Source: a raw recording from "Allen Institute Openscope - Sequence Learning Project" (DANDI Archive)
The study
Head-fixed mice on a running wheel passively watch three 2 s greyscale natural movie clips (A, B, C) during two-photon imaging of four visual cortical areas, at two depths each. Random-order sessions come before and after training sessions with the fixed sequence A-B-C.

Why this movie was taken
One of many recordings in the collection, not chosen for what it shows. Training session, repeats 340-350 of 500, 34 min in, one earlier training session on record. Awake female mouse 703102, 136 days old, Cux2-CreERT2;Camk2a-tTA;Ai93(GCaMP6f); primary visual cortex (V1), 153 µm deep. GCaMP6f in upper-layer excitatory neurons brightens when a cell fires. Left: fluorescence, fixed contrast. Right: same field as dF/F against each pixel's median in this clip, 0% black to +77% white; flickering speckle is noise. 142 frames, 0 to 59.32 s (about 0.42 s each, 4 raw frames averaged), motion-corrected, smoothed; pixel 1.2 µm. Clips run back to back: A at -1.2 s, B 0.8, C 2.8, A 4.8, repeating every 6 s. Running speed (cm/s, 3 s means from 0 s): 21 22 10 8 20 15 15 1 0 0 0 10 16 27 25 23 26 10 18 28. Averaging blurs fast events; the view may be rotated or mirrored.

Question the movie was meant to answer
Which cells change in brightness, when, and does this relate to clip, sequence position or running?

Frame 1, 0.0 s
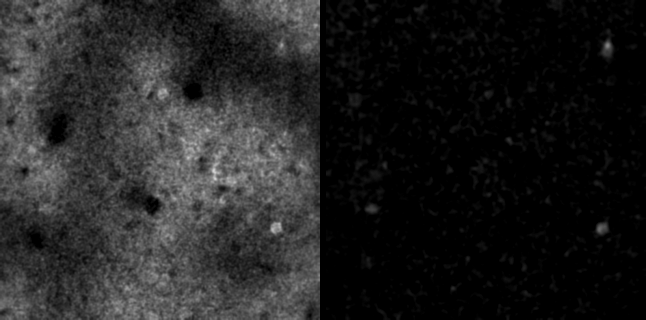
The system is the upper part of layer 2/3 in mouse V1, where excitatory pyramidal neurons receive visual drive relayed largely through layer 4, along with recurrent, feedback and neuromodulatory input. Spikes open voltage-gated calcium channels, and GCaMP6f reports the calcium that enters, rising quickly and fading over several hundred milliseconds. The diffuse glow between cell bodies is neuropil, the pooled signal of labelled dendrites and axons. Blood vessels carry no indicator, so those crossing this plane probably make the sharp dark holes, and larger ones nearer the surface the broad shadows. The experiment asks whether repeating A-B-C changes how these cells respond to each clip or to its place in the order; running matters because in mouse V1 it often raises response gain.

Now, late in clip A with the mouse running at about 21 cm/s, the population is sparsely active. Two compact, soma-sized sources on the same side of the field stand clearly above their own medians, with a weaker third on the opposite side, while most of the tissue stays near baseline. A round cell beside a vessel is bright in raw fluorescence yet barely above its median, so brightness alone does not show current firing. One frame cannot separate responses to A from running-related or spontaneous activity.

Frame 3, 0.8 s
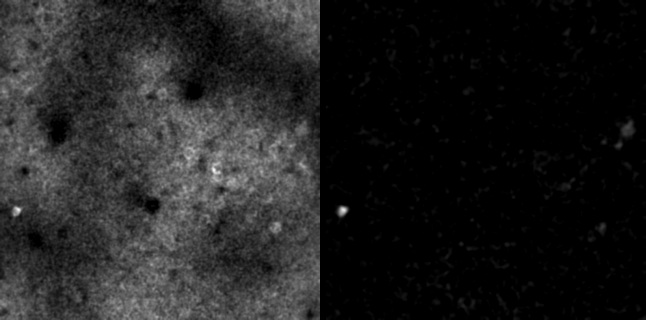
The active set turns over within a second as clip A gives way to B, with different neurons firing in brief, staggered bursts while the surrounding neuropil stays near baseline. Two of the sources active at the start are gone by 0.4 s. The third, the lower soma on the side with two sources, climbs further at 0.4 s and has mostly faded by 0.8 s, as expected if its spiking stopped and calcium was cleared. A cell in the brighter central tissue flares as a ring at 0.4 s, because GCaMP6f fills the cytoplasm but is largely excluded from the nucleus; its dF/F rise is modest, then subsides.

At 0.8 s a compact cell at the opposite edge jumps from baseline to the strongest signal so far, probably from several spikes close together. This frame falls at the A-to-B switch, so the burst could belong to the end of A, the onset of B, or neither; repeats must decide.

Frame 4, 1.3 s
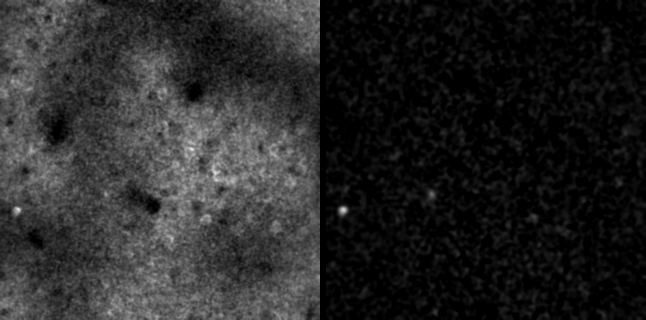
About half a second into B, the edge cell that burst at the A-to-B switch still holds the strongest signal, only slightly reduced. In other work GCaMP6f falls substantially over this time after a brief burst, so the cell probably kept spiking into B, although a very large burst with slow clearance could look similar. The two neighbouring sources still glowing at the opposite edge have faded almost to baseline, while a small spot near the central vessel rises weakly. The active set therefore stays sparse.

A faint rise has spread across the whole field within one frame. The vessels keep their profile and the tissue pattern stays put, so no depth shift is evident. Neuropil responding to B could explain the rise. However, the vessel shadows gain almost as much light as the brightest tissue, so part may be stray light from the screen or glow from outside the focal plane. The ring-shaped soma newly visible below the bright central cells is only about 10% above its median, probably the start of weak firing.

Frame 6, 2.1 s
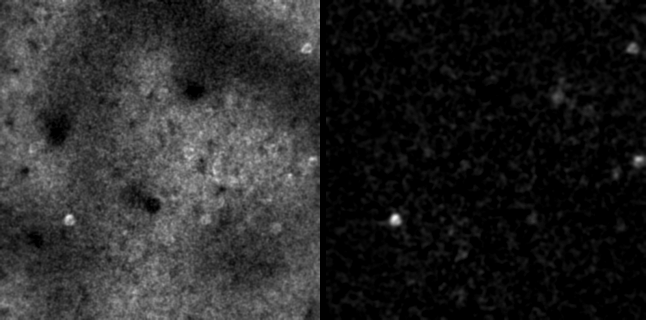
Activity passes to new neurons partway through clip B, so somata still fire in brief, staggered bursts. The edge cell from the A-to-B switch drops to about a third of its peak by 1.7 s and to baseline by 2.1 s. This fast decay argues against slow clearance as the reason it stayed bright and favours continued spiking until near 1.3 s.

About 0.9 s into B, a neighbouring soma jumps from baseline to the top of the dF/F scale, probably through a burst of closely spaced spikes, then dims but stays strong at 2.1 s. On the far side, one soma glows weakly at 1.7 s; a different edge cell nearby, and a ring-shaped soma above it, light up only at 2.1 s. The ring-shaped soma below the central cells rises weakly, then fades.

The weak field-wide rise that began at 1.3 s lasts through 2.1 s, so B seems to bring a broad signal as well as these separate bursts. Shared neuropil drive is one explanation, but vessel shadows brighten almost equally, so part may not be neuropil. Different movie features could recruit the somata in turn, but one pass cannot exclude spontaneous or running-related firing.

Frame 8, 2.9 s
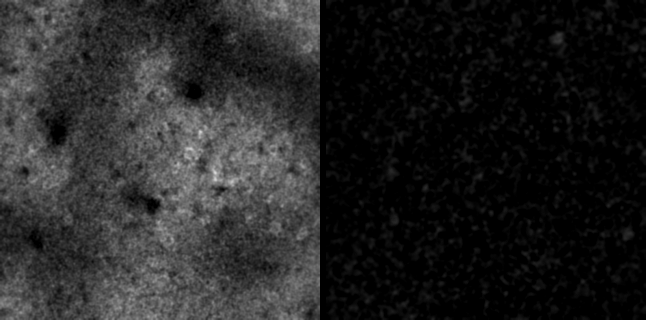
Layer 2/3 falls almost silent as B ends and C begins, after one last round of weak, staggered activity. The soma that burst in mid-B dims sharply by 2.5 s and is near baseline by 2.9 s, as expected if spiking stopped and its calcium was cleared. The far-edge cell has already faded by 2.5 s; the ring-shaped soma above it lingers weakly until then. Another soma, below the mid-B burster and nearer the edge, rises moderately at 2.5 s and is gone one frame later, probably after only a few spikes. The broad B signal also collapses by 2.5 s, before C could act, so it follows something in B rather than drifting slowly.

At 2.9 s only faint, soma-sized rises remain, with a partial return of the field-wide glow. This is too soon after C's onset to mean that C fails to drive these cells, since visual delay and indicator rise take time. The vessels and tissue pattern keep their form, so the collective fading does not need a shift in depth; the faint soma below the central cells has simply dimmed.

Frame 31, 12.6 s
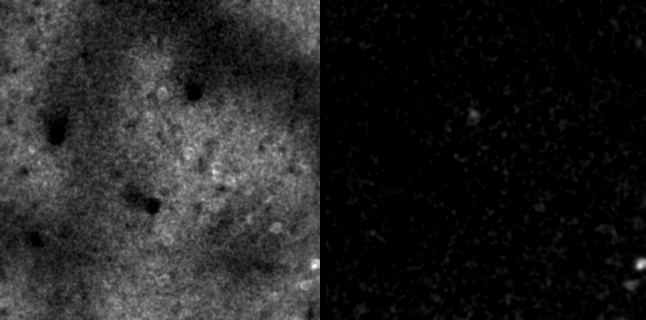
Layer 2/3 has gone through a much busier stretch, from C through a full cycle into the second A, and is now quiet again except for one edge cell. The central cell beside the vessel reaches the top of the dF/F scale at 4.2 s, about 1.4 s into C, and begins firing at 10.1 s at the same point of the next C; each time it loses most of its signal within about a second. In B the edge cell and its neighbour fire again in the same order, at 7.2 and 7.6 s. A soma below the central cells and two others near the adjoining border then burst at 8.0 to 8.4 s and fade more slowly. One of these, in the corner region, fires again and stays strong until 11.4 s, probably through sustained spiking. During A, neighbours along that edge take over in turn; the brightest peaks at 12.2 s and persists at 12.6 s, while three cells on the far side flash only at 12.2 s.

At 10.9 s, as A starts, the whole field brightens strongly for one frame, after weaker rises at 5.0 s and in mid-B. Late C drive, A onset or arousal could explain it, and part may come from outside the focal plane, because vessel shadows brighten too. The mouse averaged only 8 cm/s from 9 to 12 s, so faster running alone does not explain the activity. These second passes are the first evidence of clip-locked firing.

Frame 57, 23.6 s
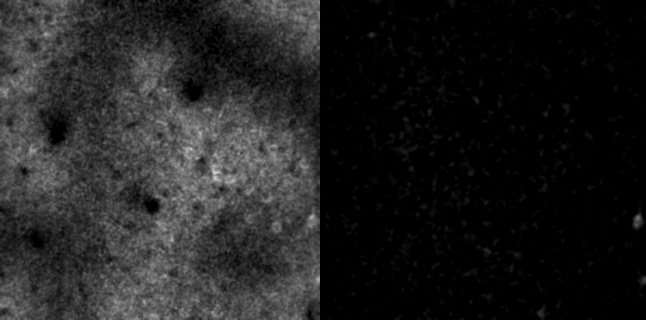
Layer 2/3 repeats much of its cycle while the mouse runs, then becomes sparse as it slows to an average of 1 cm/s over 21 to 24 s. The edge cell and its neighbour fire in order in both B passes, at 13.0 and 13.9 s (weakly in the neighbour), then at 18.9 and 19.8 s. The soma below the central cells is saturated from 13.5 to 14.7 s. The cell beside the vessel bursts late in C at 16.0 to 16.8 s, but in the next C, as running stops, it does not fire at all. In that C a ring-shaped soma inside the far edge flashes at 21.5 s and is almost gone one frame later. At 22.7 s the edge neuron that fired at 10.5 to 11.4 s peaks again; another with a tapering process, probably a dendrite, also active at 10.9 s, peaks at 23.1 s and is already dimming 0.8 s into A.

The field brightens weakly and broadly at 22.7 and 23.1 s, then returns to baseline. Similar rises came at earlier C-to-A switches and in each B, so the signal follows the stimulus cycle. Each frame averages 0.42 s, so the first of these may already include the start of A; late C drive, A onset and changing arousal cannot be separated here. The tissue pattern stays stable, so no depth shift is evident.

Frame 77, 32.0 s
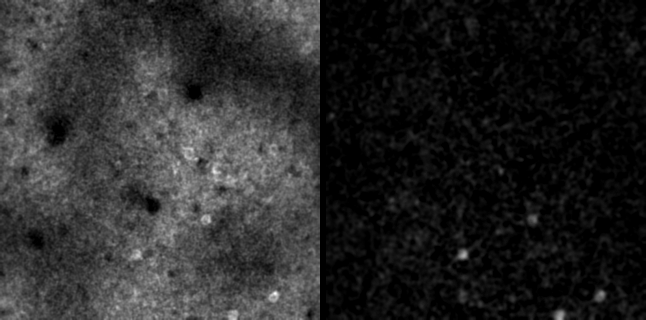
Layer 2/3 keeps several clip-locked responses while the mouse averages 0 cm/s, so running is not needed for them, but the two cells that open B drop out. Late in A at 24.4 s a soma fires strongly with thin processes glowing around it; it also fired late in A at 0.4 and 18.1 s. The cell beside the vessel bursts at 28.2 s, 1.4 s into C, after skipping the previous C. At 29.0 s, just after C gives way to A, the edge neuron with the tapering process brightens again, about six seconds after its last peak, while the edge cell below it is fading; activity through A is then slight.

The B-onset edge cell and its neighbour, which fired in all four earlier passes, stay silent after 24.8 s and again after 30.8 s. Other B cells still fire at rest: the soma below the central cells at 26.1 and 31.6 s, and a ring-shaped soma near the border at 26.1 and 32.0 s, as at 8.0 s. So stillness may lower the gain of some cells while sparing others.

The field brightens weakly at 29.0 s and more strongly by 32.0 s in B, which makes slowing an unlikely cause and shows that such rises are not special to the C-to-A switch. A fixed order cannot separate clip content from sequence position.

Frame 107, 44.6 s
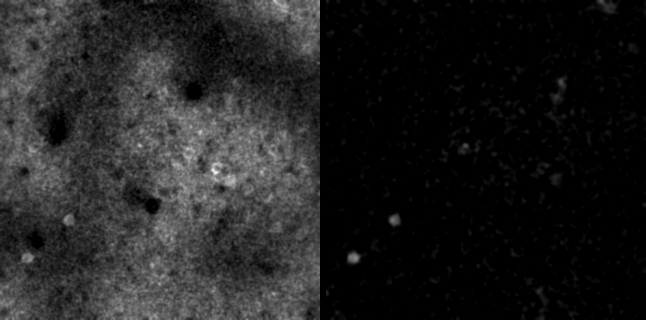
Layer 2/3 surges as the mouse begins to run again, then settles back into its repeating sequence. From about 32.4 to 35.3 s, spanning late B, C and the start of A, active somata rise from about two per frame at rest to ten or more in most frames, and neuropil stays raised. This rise is much larger in bright tissue than in vessel shadows, as expected of indicator-filled neurites, though brain movement could add to it. Running averaged 0 cm/s until 33 s and 10 cm/s from 33 to 36 s, so arousal may have risen with or just before movement. The cell beside the vessel still fires on its late-C schedule, from 34.1 and 40.0 s.

The two cells that open B, silent in both rest passes, return at 37.0 and 37.9 s. They fire again from 42.9 s and at 43.8 s, followed by the third cell below them at 44.6 s. A soma in the bright central tissue, weak in earlier passes, joins both times. The ring-shaped far-edge soma from 2.1 s fires again at 44.2 s, its partner only weakly. Late in A the soma opposite peaks at 42.5 s with glowing processes, as it did from 36.2 s.

The pair's return fits a gain increase with running: in other work locomotion enlarged layer 2/3 excitatory calcium responses during visual stimulation (PMC5030095). Inherited feature drive could time this relay, but sequence position remains possible.

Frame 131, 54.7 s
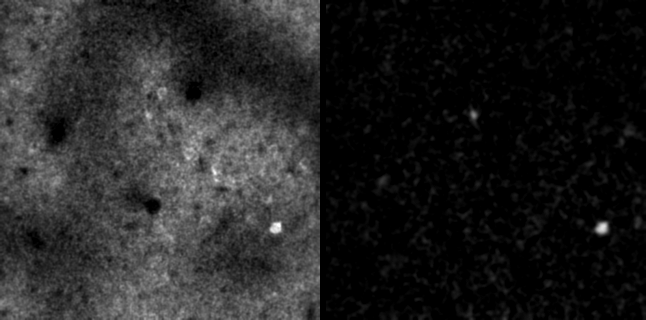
Layer 2/3 steps through another nearly complete cycle, strengthening the case for firing locked to the repeating sequence. The cell beside the vessel bursts at 46.3 and 46.7 s, and the following A is the quietest stretch since rest, although the mouse is running at about 23 to 26 cm/s, so fast running alone does not raise activity. In B the edge cell, its neighbour and the third cell fire in order at 49.2, 49.6 to 50.1 and 50.5 s. Mid-C is nearly silent, then the cell beside the vessel bursts again at 52.2 and 52.6 s and fades by 53.4 s, the same phase as at 10.5 s.

At 53.0 s, 0.2 s into A, the field brightens for about one frame, as near most earlier C-to-A switches, while several edge cells fire. Vessel shadows gain almost as much light as bright tissue, so neuropil may not account for all of it. One edge cell shows a tapering process, probably the neuron seen at 23.1 and 29.0 s, but now stays active to 53.9 s. Near A's end a soma bursts at 54.3 s with faint processes, probably the one from 42.5 s, two cycles earlier.

The mouse averages only about 10 cm/s around the switch, so fast running is not required. Movie features, learned position, or both could time these bursts; the fixed order cannot say which.

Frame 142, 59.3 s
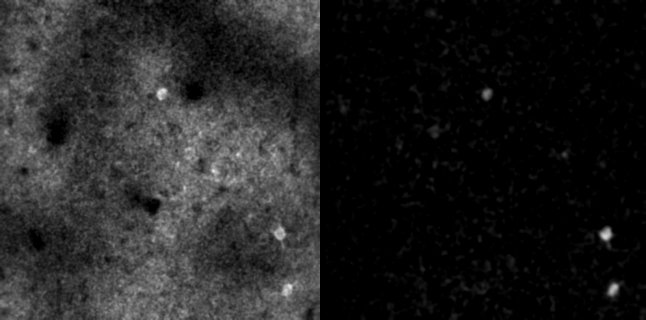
Layer 2/3 repeats both its B relay and its most reliable late-C burst. The edge cell fires at 55.1 s, its neighbour and the central soma at 55.5 to 56.0 s, and the third cell at 56.4 to 56.8 s, with the mouse running at about 18 cm/s. The tissue then falls almost silent into C, as in earlier passes.

At 58.1 s the cell beside the vessel bursts, peaks at 58.5 s and is weak by 59.3 s, the same phase as at 10.5 and 52.6 s. Average speed was 8, 10 and now 28 cm/s, and the cell also fired at rest at 28.2 s, so its timing does not depend on running speed. It skipped only the C that began at 20.8 s, as the mouse stopped; one omission cannot show that locomotion gates it.

At 58.9 s, just into A, another soma flashes for one frame with a faint field-wide rise; it seems to be the cell active at this switch at 5.0, 16.8 and 40.8 s. By 59.3 s two edge cells are bright, one with a process that is probably a dendrite, but neither belongs to the pair at 29.0 s. The cast after the switch therefore varies more than the late-C burst does. Recurrence supports locking to the repeating sequence, but comparison with random order is needed to separate movie features from learned position.

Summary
Layer 2/3 pyramidal neurons in V1 combine relayed visual drive with recurrent, feedback and arousal signals, and GCaMP6f reports their bursts as calcium rises that fade within about a second. Through most of the minute this population fires sparsely: a few somata brighten at a time and hand over to others, leaving lulls such as early C.

Many handovers recur with the six-second cycle. An edge cell opens B and its neighbour follows about 0.8 s later in eight of ten passes; both fail in the two passes at rest (from 24.8 and 30.8 s). A third cell near them follows late in B in most passes. The soma beside the central vessel bursts late in C from about 4.2, 10.1, 16.0, 28.2, 34.1, 40.0, 46.3, 52.2 and 58.1 s, in nine of ten cycles. Edge neurons, one with a probable dendrite, follow around many C-to-A switches (10.9, 23.1, 29.0, 53.0 s). The whole field also brightens weakly in every B and at most C-to-A switches.

The mouse stops from about 21 to 33 s. Firing thins but continues, then surges from about 32.4 to 35.3 s as running resumes.

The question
The movie answers much of it. Timing relative to the clips is clear for the vessel-side cell, which starts roughly 1.2 to 1.5 s into C, and for the B-opening pair.

Running is not required for the vessel-side cell, which bursts at 28.2 s at 0 cm/s and misses only the pass near 22 s. The B pair is absent in both rest passes, so running or arousal may raise its gain, as reported for many layer 2/3 excitatory neurons (PMC5030095). Stillness is not enough to silence the neighbour, however: in later sessions of this mouse, at rest throughout, apparently the same cell fires in most B clips.

Clip content and sequence position cannot be separated here, because the order never changes. A random-order session of the same mouse 13 days later helps: apparently the same vessel-side cell fires late in nine of ten C clips, whether A, B, C or grey comes next. Its timing therefore follows something in C, not an expected A.

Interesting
1. The vessel-side cell keeps nearly frame-limited timing for a minute and probably detects one feature in C. I am confident of the timing and fairly confident of this cause, given the random-order session. Its single skip here coincides with stopping, but it also skips one C in ten in sessions at constant rest, so the skip needs no change of state. Mask or reorder parts of C to find the feature, and record before training to test whether learning sharpened it.

2. As running resumes, active somata rise from about two per frame to ten or more, and afterwards the cast changes. The soma below the central cells, strong in several earlier B passes, is almost silent in the last four, while a central soma joins three of those four. In other work, V1 responses to a repeated movie kept their timing but changed gain, across weeks rather than seconds (PMC8397750). Confidence is low, because a depth drift could swap cells. Align many running onsets, with pupil size and a focal-depth check.

3. The field-wide rises recur with the clips, so they are not special to an anticipated A. In B, vessel shadows gain about as much light as bright tissue, so part may be stray screen light or out-of-focus glow; the 32 to 35 s rise is stronger in bright tissue and more likely neuropil. Confidence in a neural origin is low for the B rises. Record with the laser off, or with an activity-independent marker, during the same clips.

